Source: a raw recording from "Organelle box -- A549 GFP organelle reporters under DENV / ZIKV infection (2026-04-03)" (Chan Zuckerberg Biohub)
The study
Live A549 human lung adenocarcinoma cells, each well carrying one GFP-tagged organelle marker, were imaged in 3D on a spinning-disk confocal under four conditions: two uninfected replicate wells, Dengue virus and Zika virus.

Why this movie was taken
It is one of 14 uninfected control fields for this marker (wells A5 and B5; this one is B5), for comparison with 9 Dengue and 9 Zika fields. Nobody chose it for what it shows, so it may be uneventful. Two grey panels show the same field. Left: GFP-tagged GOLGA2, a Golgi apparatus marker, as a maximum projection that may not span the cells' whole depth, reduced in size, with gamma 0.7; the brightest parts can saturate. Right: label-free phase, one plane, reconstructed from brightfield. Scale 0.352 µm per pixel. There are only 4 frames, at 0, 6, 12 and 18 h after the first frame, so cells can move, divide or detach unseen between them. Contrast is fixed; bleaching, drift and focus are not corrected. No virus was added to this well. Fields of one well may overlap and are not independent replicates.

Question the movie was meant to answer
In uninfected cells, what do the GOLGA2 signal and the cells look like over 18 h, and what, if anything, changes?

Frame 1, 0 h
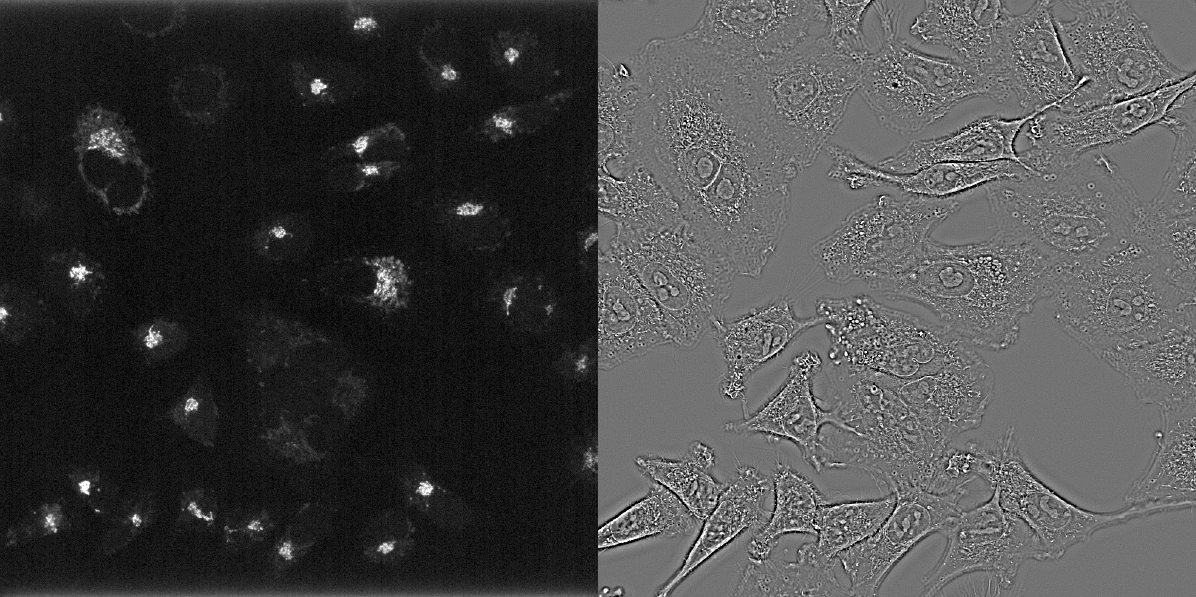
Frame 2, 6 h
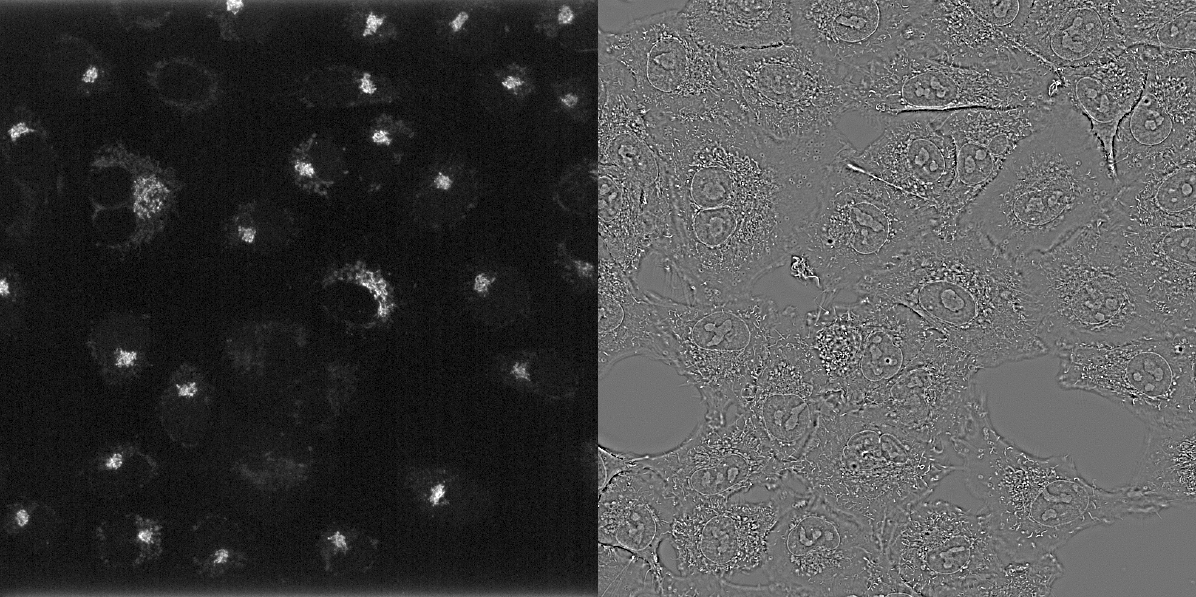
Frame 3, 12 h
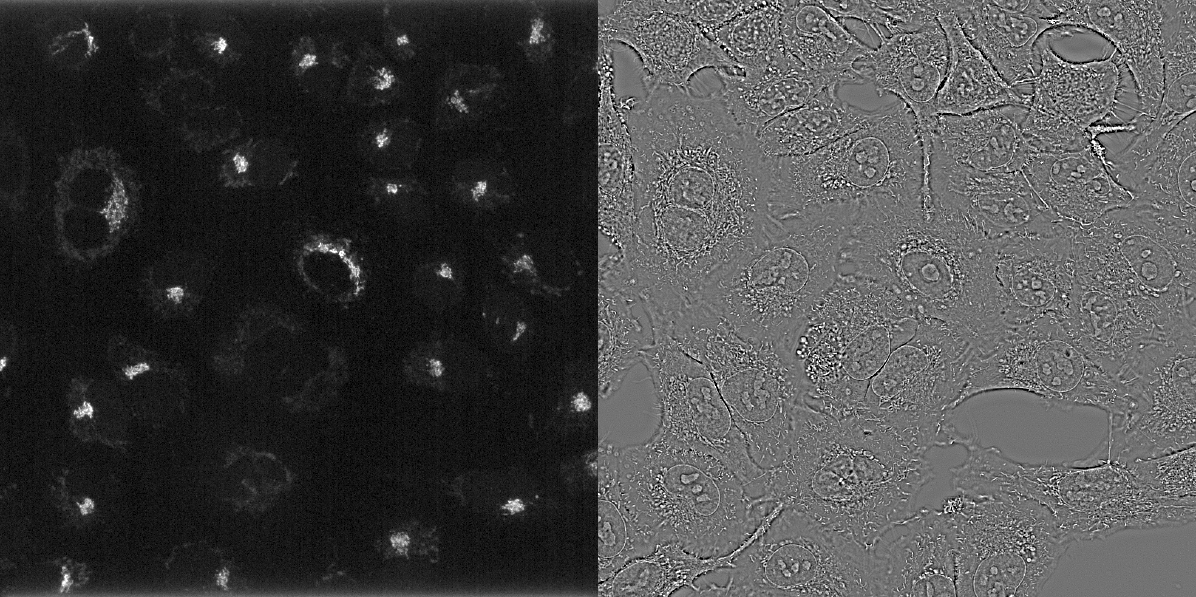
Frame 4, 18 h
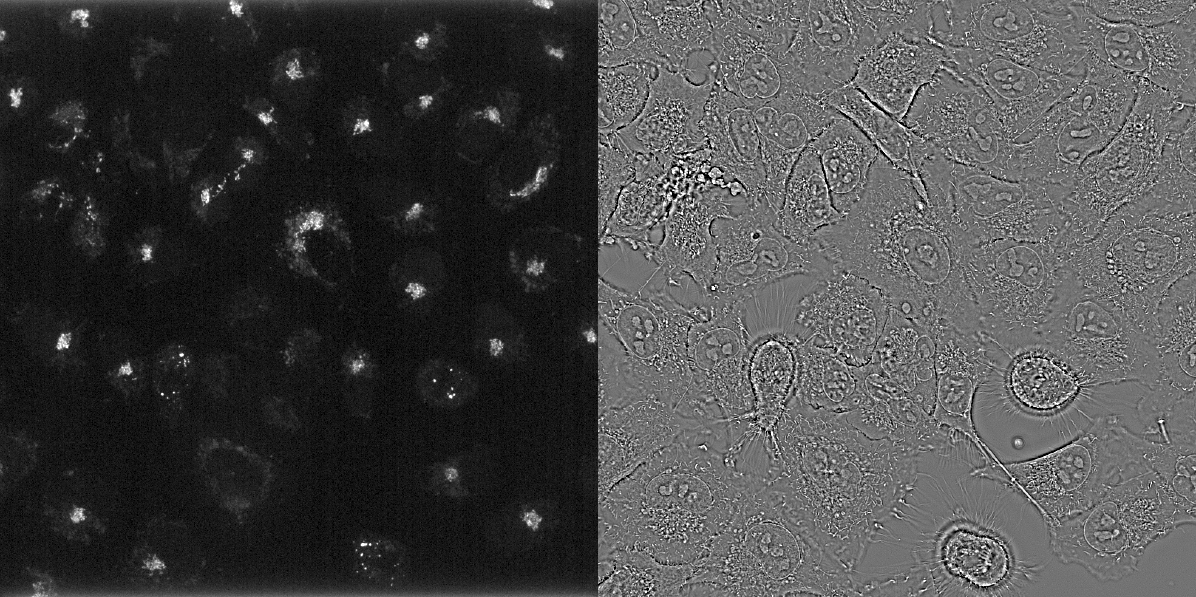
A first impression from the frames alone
A binucleate cell is replaced by about three smaller cells with scattered GOLGA2 and refractile bodies between them. Seen: the cell keeps two nuclei and a broad reticular Golgi at 0, 6 and 12 h, and its nucleoli are indistinct at 12 h. At 18 h it is no longer recognisable. Smaller cells there carry GOLGA2 puncta over haze, beside a cluster of refractile, bleb-like bodies. Established: tetraploid cells can divide in a multipolar way, and the Golgi breaks up in both mitosis and apoptosis. Inference: three products in the footprint of one binucleate cell could be a tripolar division with violent cortical blebbing or partial daughter death. Death followed by neighbours moving in is a real alternative. The scattering differs from that of other recently divided cells, which already hold compact clusters, so Golgi reassembly may be slow or failing here.

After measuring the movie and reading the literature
Two-nucleus giant cell may have divided in three
In one uninfected field, a very large lung cancer cell with two nuclei vanished within a six-hour gap and three smaller cells with scattered Golgi lay in its place round a bleb-like clump; a messy three-way division is the likeliest single explanation, but no division was seen and death with neighbours moving in remains possible.

First, what could not be tested. No division is seen: it would fall in a six-hour gap, and nuclei in the supposed daughters cannot be counted. Everything below concerns one event.

Seen. A very large A549 cell with two touching nuclei and a broad Golgi occupies the left of the field at 0, 6 and 12 h. At 18 h it is gone. In its footprint lie three smaller cells with GOLGA2 puncta over haze, round a grape-like refractile cluster. The three hold 13, 13 and 11 spots; a compact neighbour has one, blank ground none, rounded cells 6-18.

How unusual? A filter drawn after the fact from these cells picks 3 of 354 cell-frames in four uninfected movies, all three here; none of 22 measured cells at 12 h and none of 260 in the other three movies passes. But it also picks 6 of 163 in infected wells, four of them in one Dengue frame. Dispersal is therefore rare in uninfected wells but not proof of division.

Division or death? GFP (419 to 368-386) and area (885 to 811 µm2) roughly match, but any three neighbours would do as well. A Dengue-well binucleate giant that died kept 28-32% of its GFP in one rounded, blebbed body with bare ground round it; here the cluster holds 6-18%. That favours division modestly. Against it, the cluster is the largest strongly refractile object in four uninfected movies and looks like Zika-well death debris, the left-edge neighbour was too near the border to measure, and stress could scatter Golgi. I put roughly tripolar division at 50%, death with neighbours moving in at 25%, and two-way or four-way variants at 20%.

Golgi reassembly failing? Not shown. Rounded post-division pairs elsewhere are also dispersed, and the mother's Golgi was already broad.

Projection and excerpting. GFP is a maximum projection with gamma, so sums are not true amounts and puncta in overlying debris cannot be separated from puncta in cells. Projection cannot explain the giant's loss, which phase also shows. The six-hour sampling and single phase plane are what leave the cause open.

Repeats: 0 of 5 clear, one ambiguous rounded triplet.

Literature. The record reports no such event. The nearest paper opened filmed a binucleated bronchial epithelial cell dividing three ways; other opened papers show the same in induced, treated or spontaneous settings. Only the Golgi appearance would be new, and one inferred event cannot establish it. The 3D stack and virtual nuclear stain could settle it.

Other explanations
1) Giant died, detached or fragmented and neighbours moved in (about 25%). For: large refractile cluster like ZIKV_8 and DENV_7 debris; cells travel far in 6 h; the unmeasured left-edge neighbour; ordinary cells carry similar GFP; dispersed Golgi also occurs without division. Against: 0 of 22 measured cells at 12 h had the pattern; three would have to change Golgi together; modest GFP in the cluster.
2) Bipolar division plus one neighbour, or four-way division with one dead product forming the cluster (about 20%). For: GFP puncta in the debris area, smooth protrusion at (45,165). Untestable: no nuclear count.
3) One lobed, blebbing or dying cell seen as three patches (about 5%). For: common junction. Against: dark borders beneath the upper cell and between left and lower.
4) Artefact: bleaching unlikely, since the ring cell did not dim; no sign of repeated or spliced frames. Projection could merge overlying cells' puncta but not remove the giant from the phase panel.

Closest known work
NEAREST: PMC5355243 (opened): live imaging plus FISH, a binucleated human bronchial epithelial cell divides tripolarly into three daughters. Same: binucleate airway-type mother, three products. Differs: asbestos study, division filmed, no Golgi match in the passages searched. Left as new: only the Golgi appearance around one such event, if it was one.
PMC3208627 (opened): cytochalasin B-induced binucleate cells mostly enter mitosis; bipolar and tripolar outcomes filmed. Differs: drug-induced; no Golgi in passages read.
PMC6721694 (opened): polyploid cancer cells divide bipolar or multipolar or die, controls included. Differs: heat stress, MGC-803 and MCF-7.
PMC3071733 (opened): tripolar metaphase gives three daughters, interphase shape about 100 min after cytokinesis starts, some fusing. Differs: chrysotile.
PMC2289843 (opened): tripolar and tetrapolar divisions in cancer cells and HEK293, including a tetrapolar metaphase giving three nuclei. Differs: chromosome study.
PMC13325660 (opened): spontaneous tripolar mitosis in MCF10A, 1-2%, high survival. Differs: cell type; no Golgi in passages read.
PMC6199859 (opened): A549 polyploid giants after staurosporine. Differs: drug-induced; passages read show no three-way division.
PMC4891019 (opened): chrysotile, multipolar mitosis. PMC11287020 (opened): no match for A549 or tripolar.
PMC10941482 (abstract only): forced mitosis with intact Golgi gives multipolar spindles; reverse direction.

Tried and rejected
GFP conservation as proof of descent: rejected as non-specific. Dispersed Golgi as proof of recent division: rejected, 6 of 163 infected-well cell-frames share it. Death reference by a small debris box (6%): replaced by matched refractile masks (6-18% against 28-32%). Phase-correlation drift: unusable. First refractility threshold merged whole cells. Nuclear count: not resolvable. uninfected1_3 triplet as repeat: mother not traceable.

